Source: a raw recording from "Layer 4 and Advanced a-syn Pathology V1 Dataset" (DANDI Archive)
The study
Alpha-synuclein preformed fibrils, which seed Lewy-like aggregates as in Parkinson's disease and Lewy body dementia, were injected into mouse primary visual cortex (V1). Neuronal calcium was then imaged in vivo, in layer 4 (3-6 months after injection) and at an advanced stage (11-13 months).

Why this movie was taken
It is one of many recordings in the collection, not picked for what it shows. It is a spontaneous activity run in live Thy1-jRGECO1a mouse 1159, 12 months after injection; whether this mouse got fibrils or was a control is not stated. Two-photon imaging of jRGECO1a, a red calcium indicator in excitatory neurons: it brightens when they fire and does not label aggregates. Left: fluorescence, fixed contrast. Right: same field, dF/F above each pixel's 30th percentile in this clip, black 0% to white +30%; fine speckle is noise, embossed edges are tissue motion. Excerpt of 59.6 s (raw frames 2204-2803 of 3000, 10 Hz); 150 frames, each averaging 4 raw frames (0.4 s), rigidly aligned (largest shift 0 px) and smoothed in time and space, so brief events are blurred. Bleaching not corrected. Scale not recorded; view may be rotated or mirrored.

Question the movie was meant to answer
What spontaneous calcium activity, if any, occurs in this V1 field, where and when?

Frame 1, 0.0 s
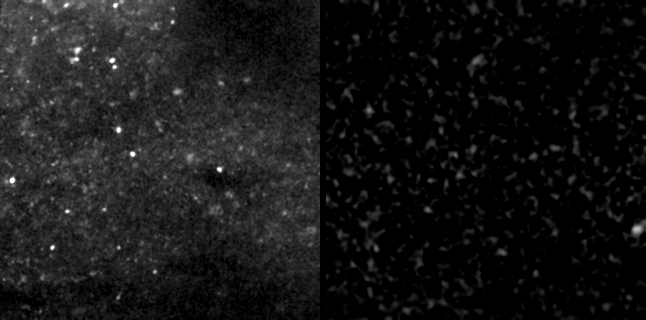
This field holds the excitatory neurons of mouse visual cortex and the neuropil of dendrites and axons between them. When a neuron spikes, voltage-gated channels admit calcium, jRGECO1a binds it and brightens, and the signal fades over hundreds of milliseconds as calcium is pumped out and the indicator releases it. With no stimulus, firing reflects recurrent cortical and thalamic input and the animal's arousal. The wider study asks whether seeded alpha-synuclein changes that activity, but this mouse's treatment is unknown and aggregates are unlabelled.

At the start the network is mostly quiet. One neuron, or a large process, near the field's edge already has raised calcium: a compact dF/F spot, roughly the size of the faint cell bodies, stands clear of the speckle and overlies a dim patch of fluorescence. Its onset, if it was a transient, came before this excerpt. The few other pale cell bodies show no comparable rise. The small, intense puncta are also silent in dF/F, so they are probably not firing cells; lysosomal jRGECO1a deposits, known from other work, or age-related lipofuscin would fit. The dark regions are probably shadowed by overlying blood vessels, so activity there could be missed.

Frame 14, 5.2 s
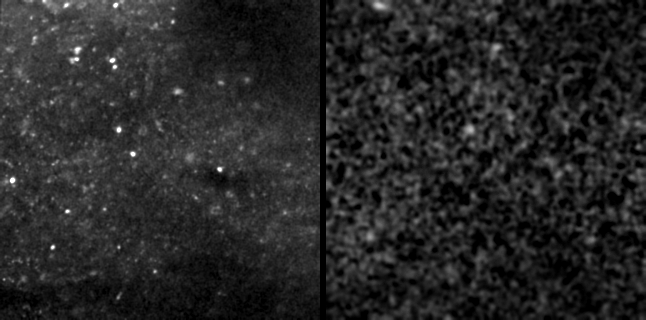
The network moves from near silence to a weak, field-wide rise in calcium. The neuropil flickers up on the side of the active edge cell at 0.8 s and falls quiet by 1.6-2.0 s. It builds again from about 2.8 s, mainly over that side and the centre, then jumps across nearly the whole field at 5.2 s. Many axons and dendrites sharing synaptic drive, perhaps during a change in arousal, would produce this. A focus shift or altered blood absorption should change the bright puncta too, and they hold steady as the neuropil brightens.

The edge cell's signal fades over the first few seconds, with a weak flicker at 3.2 s, supporting a calcium transient that began before the excerpt. A second neuron, near the centre, probably becomes active: a compact rise stands out at 4.4-5.2 s over a faint ring, as expected where jRGECO1a fills cytoplasm but little of the nucleus. Another spot comes and goes beside bright puncta at the opposite edge, where small tissue movements could mimic firing.

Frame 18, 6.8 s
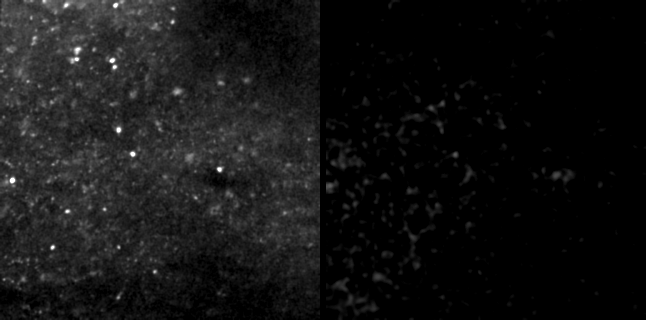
The network's shared activation peaks and then collapses. The neuropil is brightest at 5.6 s, fades at 6.0 s and is almost silent by 6.8 s, falling last on the side far from the small central shadow. Neuropil fluorescence goes from about 4% above its median to 6% below it in little more than a second, while the bright puncta keep their brightness. Blood absorption would dim both and a focus shift would blur the puncta, so a drop in neuropil calcium is the likelier cause. In Thy1-jRGECO1a mice the signal halves in 0.11-0.18 s (PMC6181368), so the sensor is fast enough to follow neurons falling silent.

Several neurons probably join the peak. A compact source at the border of the large shadow brightens sharply at 5.6-6.0 s and is gone at 6.4 s. Another forms a ring at 6.0 s, as expected of a cell body with an unlabelled nucleus, and a third blob lasts from 5.6 to 6.4 s. The central neuron has already faded by 5.6 s, so cells are not strictly synchronous. The rise beside the small shadow's bright punctum outlasts the others; it is a separate spot, about three punctum-widths away, so it is probably a small process firing.

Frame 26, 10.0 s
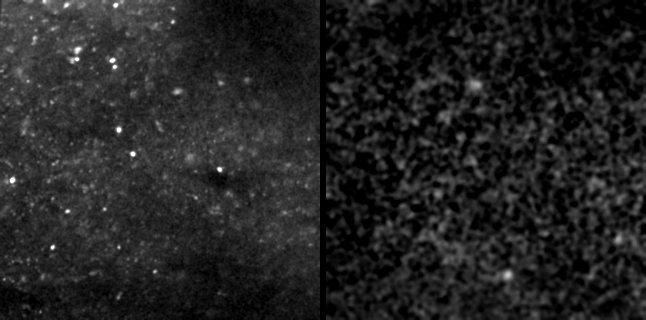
The network stays in its trough for about two seconds, then recovers to a weak, field-wide calcium level. From 7.2 to 8.4 s almost every region lies below its own baseline, even where speckle would be expected. The neuropil is about 7% dimmer than its median while the bright puncta are unchanged. That argues against more blood absorption or a focus shift and makes a shared pause in firing the best explanation; almost no compact source is active either. The rise beside the small shadow's punctum has nearly vanished by 7.2 s, so it was brief. Neuropil signal returns at 8.8 s, first mainly in the half of the field below the small shadow, and covers most of the field by 9.6 s, as renewed shared synaptic drive might produce.

Two compact sources stand out against this rise at 9.6 and 10.0 s: one beyond the central bright puncta, toward the large shadow, and a stronger one in the dim band along the opposite edge. Both are probably neurons or large processes firing. Neither overlies an obvious cell body, perhaps because resting jRGECO1a fluorescence is low there. The bright puncta hold position, arguing against large sideways movement.

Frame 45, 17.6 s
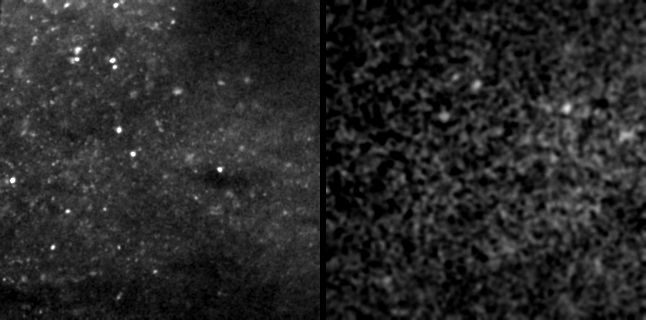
The network passes through another rise and a shallow dip, and this rise is uneven and shifts across the tissue. Neuropil calcium is raised almost everywhere at 11.2 s. By 12.4 s it is concentrated in the puncta-rich half, and at 13.6 s it extends into the large shadow. It then shrinks back and is weak by 16.4 s. Different local circuits sharing input at different moments could do this; within the shadow, little resting signal makes dF/F less certain.

Individual sources are more convincing. The one beyond the central puncta at 10.0 s reappears in the same place at about 14 s and again at 17.6 s, with a weaker neighbour also seen at 10.0 s. The spot beside the small shadow's punctum returns at 12.8-13.6 s, and the edge cell active at 0 s at 15.2-16.4 s. Another source, in the puncta-rich half, is bright at 12.4 and 15.2 s. Recurrence in place suggests the same neurons or processes firing again. At 14.8 s two or three spots light up in a short row above the central puncta, perhaps one dendrite crossing the focal plane. At 17.6 s neuropil recovers mainly around and below the small shadow, and a compact source brightens between the two shadows.

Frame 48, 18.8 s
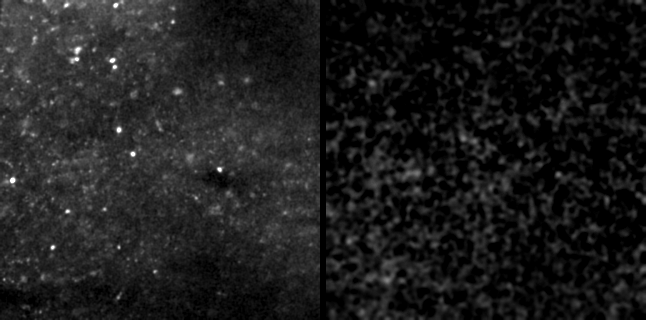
The network's partial recovery lasts only about a second before it fails again. Neuropil calcium spreads from around the small shadow to most of the field by 18.0 s. By 18.4 s its balance has shifted toward the opposite, puncta-rich side, where a weak remnant survives at 18.8 s while the rest drops toward or below baseline. Shared input ebbing at different times across local circuits could do this.

Individual neurons or processes follow their own timing. The source beyond the central puncta has faded by 18.0 s, just as a diffuse neighbour nearer the large shadow appears. The source between the two shadows has dimmed markedly by 18.4 s, while another, at the field's edge beyond the small shadow, is most compact at 18.0 s and gone by 18.8 s. Such staggered, local decays, while the resting image stays in place, are probably calcium clearance after brief firing rather than tissue motion.

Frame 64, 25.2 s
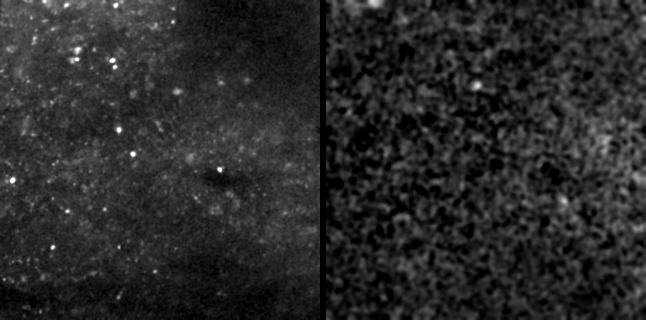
The network falls into another trough, about as deep as that at 7-8 s, then recovers in an activation that moves across the tissue. At 20.0 s almost every region is below baseline, yet the bright puncta do not dim, so a shared pause in firing is more likely than blood absorption or defocus. Neuropil calcium returns weakly by 20.8 s and almost field-wide by 22.0 s. It retreats into the puncta-rich half by 24.0 s, then at 25.2 s is strongest near the opposite edge, as local circuits receiving input in turn might produce.

Neurons or processes again act individually. A faint source beside the small shadow's punctum shows at 20.4-20.8 s, where one was active at about 6 and 13 s; a different one, farther below the shadow, brightens at 24.8-25.2 s. The source between the two shadows returns at 21.6-22.4 s and the one beyond the central puncta at 25.2 s, each at its earlier site, suggesting repeated firing. Another flares in the puncta-rich half at 21.6-22.0 s. The spot at the field's edge at 24.0-25.2 s lies by a bright punctum, but the tissue does not shift, so it is probably active too.

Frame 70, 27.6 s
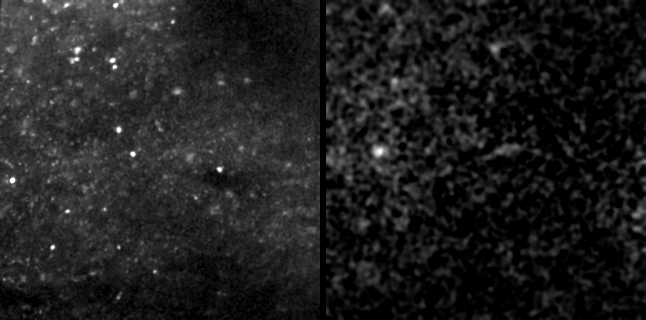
The shared neuropil activation ebbs, then returns on the other side of the tissue, while single sources fire in sequence. Calcium is still raised across much of the field at 25.6 s but is back near its median level by 26.4 s, with a weak remnant toward the field's far lower edge. From 26.8 s it rebuilds in the puncta-rich half, which stands apart by 27.6 s. Local circuits receiving input at different times could do this; such opposed changes argue against a uniform brightness shift.

As the source near the central puncta fades, two others, below the upper puncta cluster and between the two shadows, peak around 26.0 s and dwindle by 26.4 s; both sites were active earlier. One on the large shadow's border, where a source fired at 5.6-6.0 s, peaks at 27.2 s, and another in the puncta-rich half is still strong at 27.6 s. Their offset timing makes them probably individual neurons or processes firing. A faint, elongated rise beside a pale cell body from 27.2 s could be a dendrite, or slight tissue movement.

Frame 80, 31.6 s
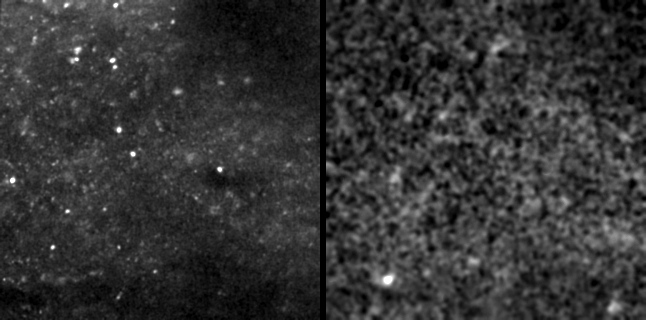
The network settles at a weak calcium level, dips, then reactivates in two steps to its strongest rise so far. The source in the puncta-rich half has almost faded by 28.4 s and the elongated rise has gone, so each was brief. Neuropil ebbs by 29.6 s, lasting longest in the half nearer the upper puncta, then returns almost field-wide at 30.0-30.4 s. It falters at 30.8 s, mostly away from the puncta-rich half, before rising strongly at 31.6 s, especially below and beyond the small shadow. The bright puncta do not brighten with it, so renewed shared input is a better explanation than a change in focus or blood absorption.

One source beside the lower dim band appears at 30.4 s with a weaker neighbour, brightens at 30.8 s while the surrounding neuropil weakens, and stays bright at 31.6 s after the neighbour fades. That independence, with the resting image steady, points to a neuron or large process firing repeatedly rather than a global artefact. At 31.6 s the source at the large shadow's border returns where it was at 27.6 s. Faint rounded rises near pale cell bodies below the small shadow may be somata joining in, but they barely exceed the background.

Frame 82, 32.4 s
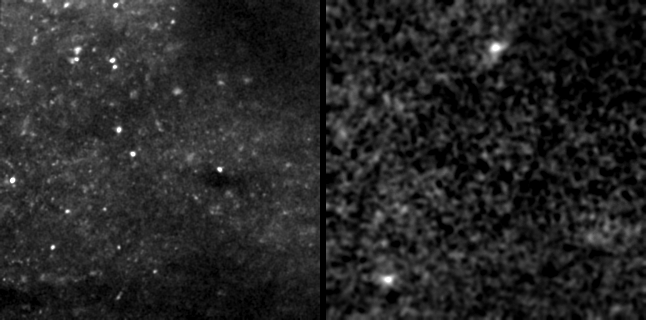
The network's shared activation ebbs over about a second while two individual sources stay active. Neuropil calcium weakens at 32.0 s and by 32.4 s is patchy around the small shadow and toward the large one, though the field as a whole is still somewhat raised. A stronger remnant persists in the puncta-rich half, and a diffuse patch survives beyond the small shadow, as shared input ebbing unevenly could produce.

The source at the large shadow's border does the opposite, climbing from a faint patch at 31.6 s to a compact, intense spot by 32.4 s. Calcium building up over successive spikes in one neuron or large process would probably explain this rise against a falling background. The source beside the lower dim band stays strong and dims only slightly, suggesting continued firing, since the indicator alone would lose half its signal within a frame. A third, near the far lower edge, has nearly gone by 32.4 s. The rounded rises near the pale cell bodies vanish by 32.0 s, so they remain weak evidence for somatic firing.

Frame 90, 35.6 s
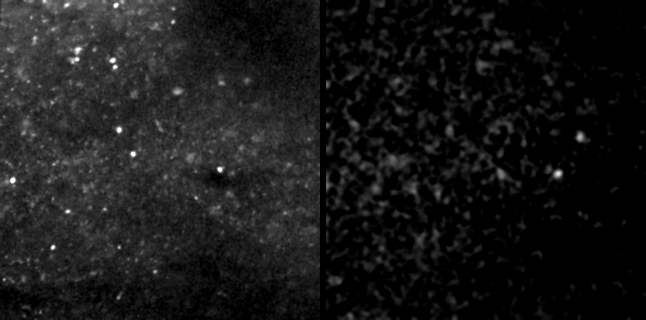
The network's shared activation rebuilds and then collapses unevenly. Neuropil calcium is raised almost field-wide by 33.6-34.0 s, weakens at 34.4 s and by 35.2 s lies below baseline across the large shadow and the tissue beyond the small one. A weak remnant survives in the centre and puncta-rich half. On the darkened side the neuropil falls by about 4% while the bright puncta there do not dim. A tilting focus or a dilating vessel should have affected both, so local circuits on that side probably fell silent.

Individual sources change over. The signal at the large shadow's border stretches into a streak at 32.8 s and gives way to two separate spots by 33.6 s, probably neighbouring processes firing in turn; these fade by 34.4 s. The lower-band source has gone by 33.6 s. A compact source just beyond the small shadow brightens at 33.6 s, where one was active at about 6 and 13 s, fades by 34.4 s and returns in place at 35.2-35.6 s, joined by another farther out. Both brighten while their surroundings darken, so they are probably neurons or processes firing.

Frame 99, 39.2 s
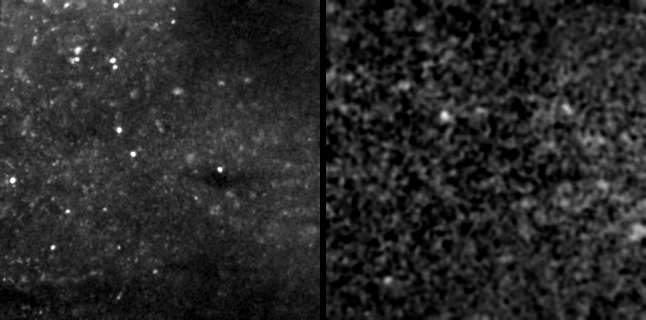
The network's one-sided trough ends in a brief, nearly field-wide recovery, followed by a second dip and another rise. Neuropil calcium returns by 36.8 s even across the large shadow, fades by 37.6 s and is sparse at 38.0-38.4 s. By 39.2 s it is raised again, most strongly beyond the small shadow and toward the large one, as renewed shared input could produce.

Individual sources persist through these swings. The one just beyond the small shadow stays intense until 36.8 s, then is gone by 37.6 s; its outer neighbour has already dimmed by 36.0 s, so the two were not driven in lockstep. A source at the large shadow's border peaks at 36.8 s. The edge cell active at 0 and 16 s, over a pale oval that is probably its soma, climbs from 37.6 to 38.4 s while the neuropil falls, as repeated spiking in one neuron probably would. The lower-band source active at 30.4-33.2 s is visible again from 36.8 to 39.2 s, suggesting sustained firing. By 39.2 s, a spot near the central puncta, also seen at 14.8 and 17.6 s, has returned.

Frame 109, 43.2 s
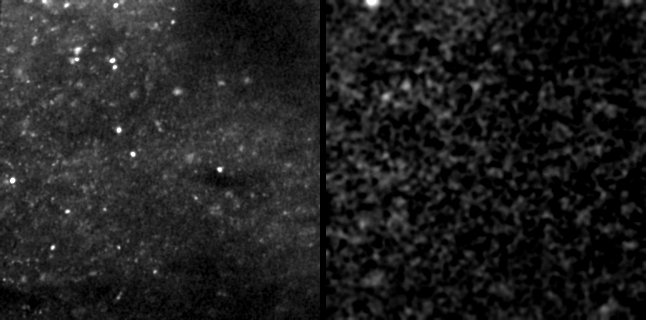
The network ebbs from its field-wide rise to about its median level by 40.0 s, recovers by 41.2-42.0 s, most strongly around and beyond the small shadow, then loses calcium signal on that side by 43.2 s, leaving a weak remnant in the puncta-rich half. Renewed and ebbing shared input could produce this. A spot over an edge punctum is visible at 40.0-40.4 s, absent at 41.2-42.0 s and intense at 43.2 s. Other puncta neither move nor change brightness then, so a bright neuron or process beside that punctum is probably firing.

Several sources stand out at the first ebb, so they are probably neurons or processes firing. The one near the central puncta is fading at 40.0 s as a neighbour toward the large shadow appears briefly. One below the upper puncta cluster stays active from 39.6 to 42.8 s, dimming in the middle, far longer than the indicator's own decay and so probably sustained spiking. The one between the two shadows is bright at 40.0-40.4 s, weakens and returns in place at 42.0-42.4 s. The lower-band source flares again at 41.2 s, and the edge cell at 41.2-41.6 s.

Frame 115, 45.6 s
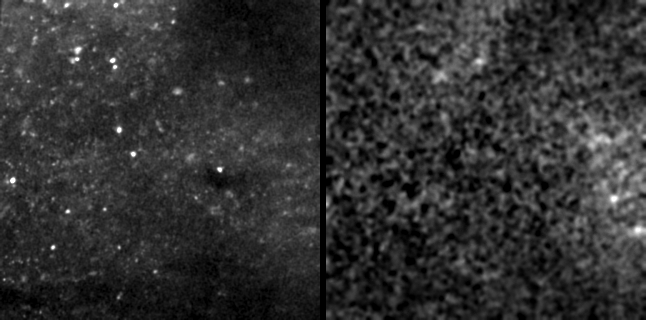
The network falls into its deepest trough so far, then reactivates strongly from one side. By 44.0-44.4 s nearly every region lies below baseline, the neuropil reaching about 8% below its median, while the bright puncta stay as bright as before. A field-wide pause in firing therefore fits better than blood absorption or a focus shift, and almost no compact source is active. The edge-punctum spot has almost gone by 43.6 s and stays absent through the deepest phase.

Neuropil calcium returns faintly at 44.8 s and climbs steeply to a field-wide rise by 45.6 s, strongest in the tissue beyond the small shadow. The recurring edge cell there leads, visible at 44.8 s, intense at 45.2 s and slightly weaker at 45.6 s while the neuropil still rises; a second source, closer to the shadow, strengthens from 45.2 to 45.6 s. Their compactness and separate timing suggest neurons or processes firing within a patch receiving strong shared input. Two weaker spots in the puncta-rich half at 45.6 s are less certain, since one lies by bright puncta.

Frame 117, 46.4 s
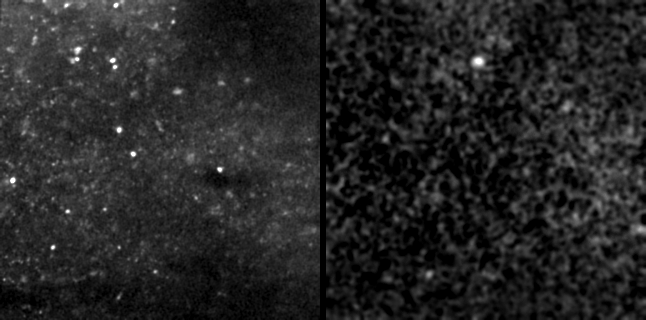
The shared activation ebbs while one individual source takes over. Neuropil calcium has already weakened in the centre and far puncta-rich tissue at 46.0 s but holds beyond the small shadow, then falls there too, leaving a modest residue by 46.4 s. The patch that was most strongly activated thus fades last, as ebbing shared input would allow.

One of the two doubtful spots, the one between the upper puncta and the large shadow, becomes intense at 46.0 s and stays so at 46.4 s against the falling background. It overlies no bright punctum, so it is now probably a neuron or process spiking repeatedly; its neighbour by the puncta fades.

Beyond the small shadow, the inner source weakens by 46.0 s, and the edge cell disappears, then returns weakly at 46.4 s. A loss within one frame is not too fast for jRGECO1a, which halves in 0.11-0.18 s in these mice (PMC6181368), so the edge cell probably paused and fired again. A faint spot also appears near the lower dim band, where the weaker neighbour was at 30.4-31.2 s.

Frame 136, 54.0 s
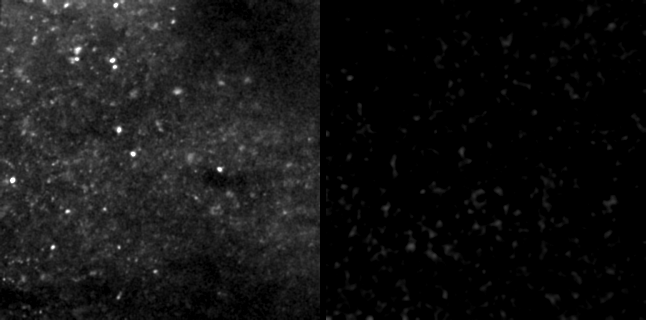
The network's shared activation ebbs, flares on one side, spreads, then collapses into another deep trough. Neuropil calcium is near its median at 47.6-48.0 s. At 48.8-49.6 s a patch beyond the small shadow, toward the large one, lights up strongly while the opposite side darkens, and a compact source at its heart rises by nearly 40%, the most focal burst so far. By 50.4 s the activity is weighted farther down that side, and by 52.4 s it is field-wide. Local circuits driven in turn could do this. At 54.0 s nearly everything is falling below baseline while the puncta hold position and brightness, as a shared pause in firing would leave them.

Individual sources keep recurring. The one below the upper puncta cluster returns at 47.2-48.4 s, just before a pair flickers between the upper puncta and the large shadow at 48.4 s. The source between the two shadows returns at 50.0-50.4 s. The edge cell and the source on the large shadow's border both peak near 51.2 s against dim surroundings, so each is probably a neuron or process firing. Two more appear in the puncta-rich half at 52.0-52.4 s.

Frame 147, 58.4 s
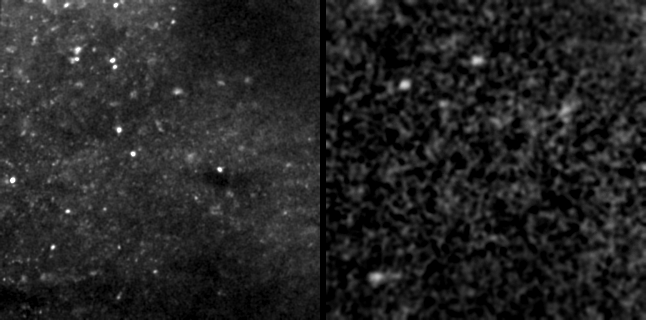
The network emerges from its trough in an activation that moves from one side of the tissue to the other. Neuropil remains mostly below baseline at 54.8 s, returns by 55.6 s and is strongest in the upper puncta-rich tissue at 56.0 s. By 57.6 s its weight lies beyond the small shadow, toward the large one, and by 58.4 s it is weak but nearly field-wide. Local circuits recruited in turn could do this.

Individual sources fire in sequence within it. One below the upper puncta cluster is intense at 55.6-56.0 s and gone by 56.8 s; the source on the large shadow's border is active at the same time. One between the upper puncta and the large shadow then becomes intense, at the site active at 46.4 s, and faint matching fluorescence supports a real calcium rise. It brightens by about half, the largest rise so far seen in a compact source apart from the lower-band one, holds through 57.6 s and dims by 58.4 s, as repeated spiking followed by calcium clearance would predict.

At 57.6 s a source beyond the small shadow returns where one fired at 45.6 s. At 58.4 s the one near the upper puncta active at 47.6 s returns, and an elongated one appears beside the lower dim band; the latter may be a process, though slight movement could stretch it.

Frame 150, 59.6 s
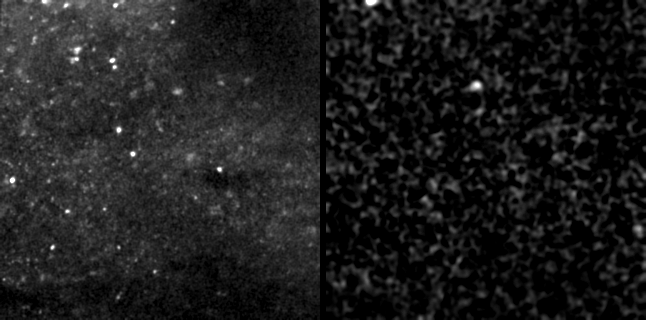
The network's weak shared activation ebbs into a shallow dip as the excerpt ends. Neuropil calcium has faded by 58.8 s, lasting longest between the small and large shadows, and is sparse by 59.2 s. The slight return at 59.6 s is uncertain because that frame is noisier.

Individual sources change over. The two near the upper puncta and toward the large shadow fade sharply by 58.8 s, and the lower-band source shrinks and is gone by 59.2 s. The edge cell beyond the small shadow, the site active at the start, returns at 58.8 s, holds through 59.2 s and dims by 59.6 s. The source beyond the central puncta, toward the large shadow, is faint at 59.2 s and intense at 59.6 s, where it was at 10.0, 17.6 and 25.2 s. Their separate timing against a dark background makes both probably neurons or processes firing again. The spot on the upper edge brightens throughout; it overlies a punctum, but the tissue around it does not shift and other puncta do not change, so it too is probably active.

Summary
Excitatory neurons in this V1 field signal spiking through jRGECO1a, which brightens when calcium enters and dims as calcium is cleared and unbinds. The movie showed two patterns. Neuropil signal rose and fell across much of the field every few seconds, peaking near 5.6, 11, 18, 22, 25, 31.6, 39, 41.6, 45.6, 52.4 and 58.4 s. Deep troughs came near 7-8, 20, 44 and 54 s and a one-sided one near 35 s; between troughs and peaks it changed by about 10%. Its strongest region often shifted, most sharply at 49 s. The bright puncta, seen through the same tissue, did not change with it, so blood absorption, focus and movement are unlikely to be the main cause and shared synaptic activity is the best explanation.

Small sources brightened by roughly 20-50% for about one to a few seconds. Many recurred in place: the edge cell near 0, 16, 38, 41.6, 45, 51 and 59 s, one on the large shadow's border near 6, 27, 32, 51 and 56 s, and one beyond the central puncta near 10, 14, 17, 25, 38, 53 and 59.6 s. They were not clearly more synchronous with one another than chance, but more were active when neuropil was high and few in deep troughs.

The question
Largely answered. Spontaneous activity is very probably present: field-wide neuropil swings, and brief transients in scattered neurons or processes throughout the field. The clearest sources are the lower-band one at 30.4-33.2 s, which outlasts a neuropil fall, the focal burst at 49.2 s, and the one near the large shadow at 57.2 s. Zero is each pixel's 30th percentile, so some below-baseline time is expected; its field-wide synchrony is not. Most sources cannot be assigned to somata, and nothing here shows an effect of alpha-synuclein.

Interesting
First, certain sites are active again and again over a minute. A small, repeatedly active subset could reflect stable connectivity or high excitability. I am confident of the recurrence, less that each is a single cell. Longer recordings with a structural label and a z-stack would identify the sources.

Second, neuropil swings every few seconds, its strongest region moves, and sources join in when it is high. This could be arousal-linked or thalamic input recruiting local circuits in turn. In other V1 recordings neuropil is highly coherent across the field, more so under light anaesthesia than in quiet wakefulness (PMC5519560), so brain state matters, and it is not reported here. Haemodynamic changes can alter two-photon signals, by about 1% on average at running onset in GFP controls (PMC12119086), less than these swings. I am confident the swings are not mainly optical, less so in the large shadow, where few puncta test it, and unsure of their driver. Pupil, locomotion and local field recordings would help.

Third, bright puncta mostly keep their place and brightness. jRGECO1a is known to accumulate in lysosomes in Thy1 lines (PMC6181368), and lipofuscin is possible at this age; which applies here is a guess. Emission spectra, unlabelled age-matched mice and post-mortem LAMP1 and phospho-synuclein staining could tell.

